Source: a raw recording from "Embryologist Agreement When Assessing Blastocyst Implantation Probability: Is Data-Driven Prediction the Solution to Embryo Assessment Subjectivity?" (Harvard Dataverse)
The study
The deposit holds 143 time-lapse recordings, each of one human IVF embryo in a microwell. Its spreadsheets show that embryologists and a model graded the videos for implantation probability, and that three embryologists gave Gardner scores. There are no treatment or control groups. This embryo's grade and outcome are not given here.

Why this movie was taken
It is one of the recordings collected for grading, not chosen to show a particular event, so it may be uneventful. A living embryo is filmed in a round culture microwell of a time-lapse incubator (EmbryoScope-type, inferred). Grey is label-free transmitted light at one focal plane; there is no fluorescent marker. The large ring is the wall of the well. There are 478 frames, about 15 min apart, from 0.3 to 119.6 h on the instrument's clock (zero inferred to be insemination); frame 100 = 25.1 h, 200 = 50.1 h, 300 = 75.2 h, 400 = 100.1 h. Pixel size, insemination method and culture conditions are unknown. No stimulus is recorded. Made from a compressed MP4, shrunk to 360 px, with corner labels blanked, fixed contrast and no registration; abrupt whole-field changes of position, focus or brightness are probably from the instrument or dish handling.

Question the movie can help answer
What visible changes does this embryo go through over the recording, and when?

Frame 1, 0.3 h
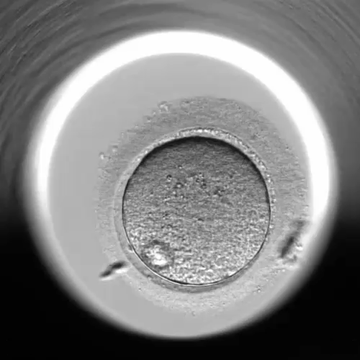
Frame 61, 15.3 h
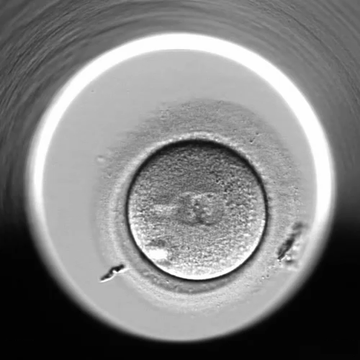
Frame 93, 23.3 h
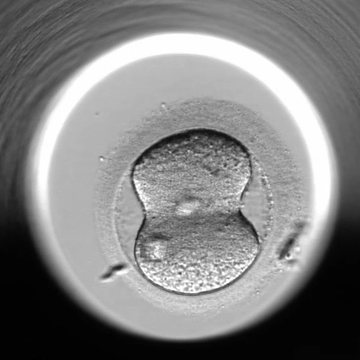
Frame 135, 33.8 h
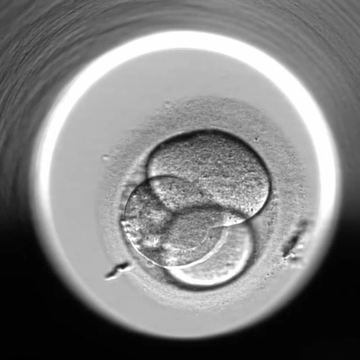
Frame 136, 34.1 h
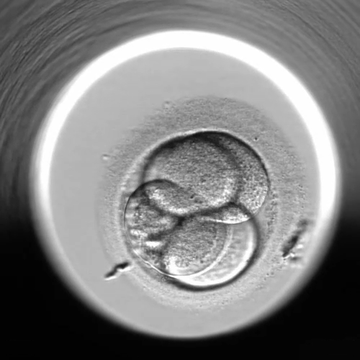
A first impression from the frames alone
A refractile egg body may be followed down one lineage into the blastomere that later ruptures. Seen: a refractile patch sits near the egg cortex from 0.3 h. A patch lies in the lower blastomere at 23.3 and 30.8 h, beside the ruffled cell at 33.8 to 44.6 h, and in the outer cell at 47.8, 61.6 and 64.8 h. That cell loses its edge between 67.1 and 67.3 h, and the patch stays in the debris at 68.3 to 75.1 h. Established: eggs can hold refractile (lipofuscin-like) inclusions that do not divide and pass to only some daughters. Inference: one lineage may inherit both the inclusion and a liability, so loss of a single cell days later could trace to the egg. This is a coincidence in one embryo. A polar body lying over the cells is the main alternative, and identity is not continuous across every division.

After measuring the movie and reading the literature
Bright egg patch may be a polar body
A bright patch on this human egg, proposed as an inclusion inherited by a cell that bursts three days later, may well be a polar body lying over the egg and is lost from view three times, so although one cell does appear to burst at about 67 hours, the film does not link the two.

The reader proposed that a refractile inclusion in the egg can be followed into the one blastomere that bursts on day 3. Both ends of that story are visible in this 1 embryo; the connection is not shown, and whether the patch lies inside the egg cannot be tested in one focal plane.

Near the egg margin, from 0.3 h to first cleavage, there is a strong bright patch at about 0.79 of the egg radius. At 67.3 h the outer left cell loses its dark edge within one 15 min step: its margin rises from 87-98 grey levels to 145 and stays high, while granular material fills the space to the zona. This looks like lysis (inference; cause untested), and the embryo still makes an expanded blastocyst (supplied frames).

What is the patch? A second, fainter patch appears immediately beside it at 2.8 h, absent before then, and moves to a calculated 35-39 degrees away if both lie on the same side. In 2 of 2 other movies with a plain first polar body, a second joins it at 2.75-4.5 h. A pronucleus outline is first seen beside the second patch, as expected near a second polar body, and that patch lies near the first furrow. The simplest reading is two polar bodies seen over or under the egg, about 65%. Against it: only 1 of 2 pairs matches the separation, QJED shows no plain margin body in its first frames, and fine texture in frames 1-6 suits a mid-plane body, though not at frames 86-92.

Can it be followed? No: there are three gaps. The patch fades by frame 102, and re-emerges at 113 joined to fragments that swept across the cell. It breaks into stripes from 32 to 46 h and merges with a cell rim from 51.6 to 61 h. Forward and backward tracks disagree in the last gap. The final body stays within about 7 px while the cell's boundary disappears, which fits a fragment outside the cell or an inclusion held in debris.

Single-plane projection could by itself put an overlying body 'inside' a cell; clipping and compression further hide its edges.

The approach itself is established: 201 refractile bodies were traced to blastocyst at seven planes, without apparent hindrance, though such eggs as a group do somewhat worse. No carrier-cell lysis report was found in a few searches, and this track adds no evidence for it. No comparable rupture was seen in sampled frames of 3 other movies. The Human Reproduction paper could not be opened. Value: low.

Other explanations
(1) Large lipofuscin refractile body in the cytoplasm: about 25% for the zygote patch. For: inside the egg outline; texture best at frames 1-6; found in 21.0% of mature eggs in one series; such bodies persist to blastocyst. Against: the second patch appears beside it at PB2 time; such bodies are described as almost unchanged in size, yet this one fades and splits at 25-46 h, unless those are overlying fragments.
(2) Other (vacuole, organelle cluster, surface debris): about 10%; not tested.
(3) Inclusion inherited and contributing to rupture: about 3%. For: in 1 of 1 embryo a compact body lies in the outline of the cell that bursts. Against: three gaps, no counted carriers or sisters.
(4) The body at frames 244-300 is a vesicle or fragment unrelated to the egg patch: about 45%, compatible with the main reading. Staying within about 7 px while the boundary vanishes fits this, but also an inclusion held in debris.
(5) Edge loss is only focus change or rearrangement: about 7%. Against: one 15 min step, persistent granular filling, no jump in whole-field difference (26.4 then 26.1). For: other cells were dividing then.

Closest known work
Nearest: PMC7571684 (opened): 201 large refractile bodies in 143 fertilised eggs traced from zygote to blastocyst at 7 focal planes, 15 min intervals. Same: an egg body as lineage marker. Differs: seven focal planes; selected for normal 2- to 8-cell stages; the passages read report no carrier-cell lysis, and the authors judged that the bodies did not hinder their results. Left as new here: nothing demonstrated; only an untested idea that the carrier cell is the one lost.
PMC6955588 (opened): eggs with bodies of 5 um or more have lower day-5 blastocyst rate (45.8 vs 52.2%) and implantation (24.2 vs 42.2%). Differs: whole-embryo outcome, no single-cell fate in the part read.
PMC11989818 (opened in passages): second polar bodies may move, ruffle, shrink or fragment; female pronucleus appears near PB2. Differs: not about inclusions or blastomere loss.
PMC6006714 and PMC9116052 (openings only): blastomere loss common after freezing-thawing; here no freezing is recorded.
PMC13221487 (opening only): PB2 position sets the polar axis against the first cleavage plane.

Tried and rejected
Nearest-peak tracking from frame 1 to 300: rejected as proof of identity; it jumped to fragments at 103-112 and to the cell rim after about 210. Backward tracking from 256 and 115 did not bridge the gaps. Fine texture at two focus states as an inside/outside test: inconclusive (clipped at 255; high at frames 1-6 but not at 86-92). Texture in the lower perivitelline box as a lysis measure: flat across the event (33.5 to 32.8), because the box included static zona and well; the upper box also fell (43.3 to 38.0). The edge profile and cell-region texture (24.6 to 33.4) did change. Hough circle radius was unstable (67-80 px), so angles are approximate. A small bright dot at the lower-left margin at frames 9-24 is unexplained; it looks too small for a polar body. An earlier comparison of the frame-102 contrast with background from a different filter was invalid and is withdrawn.

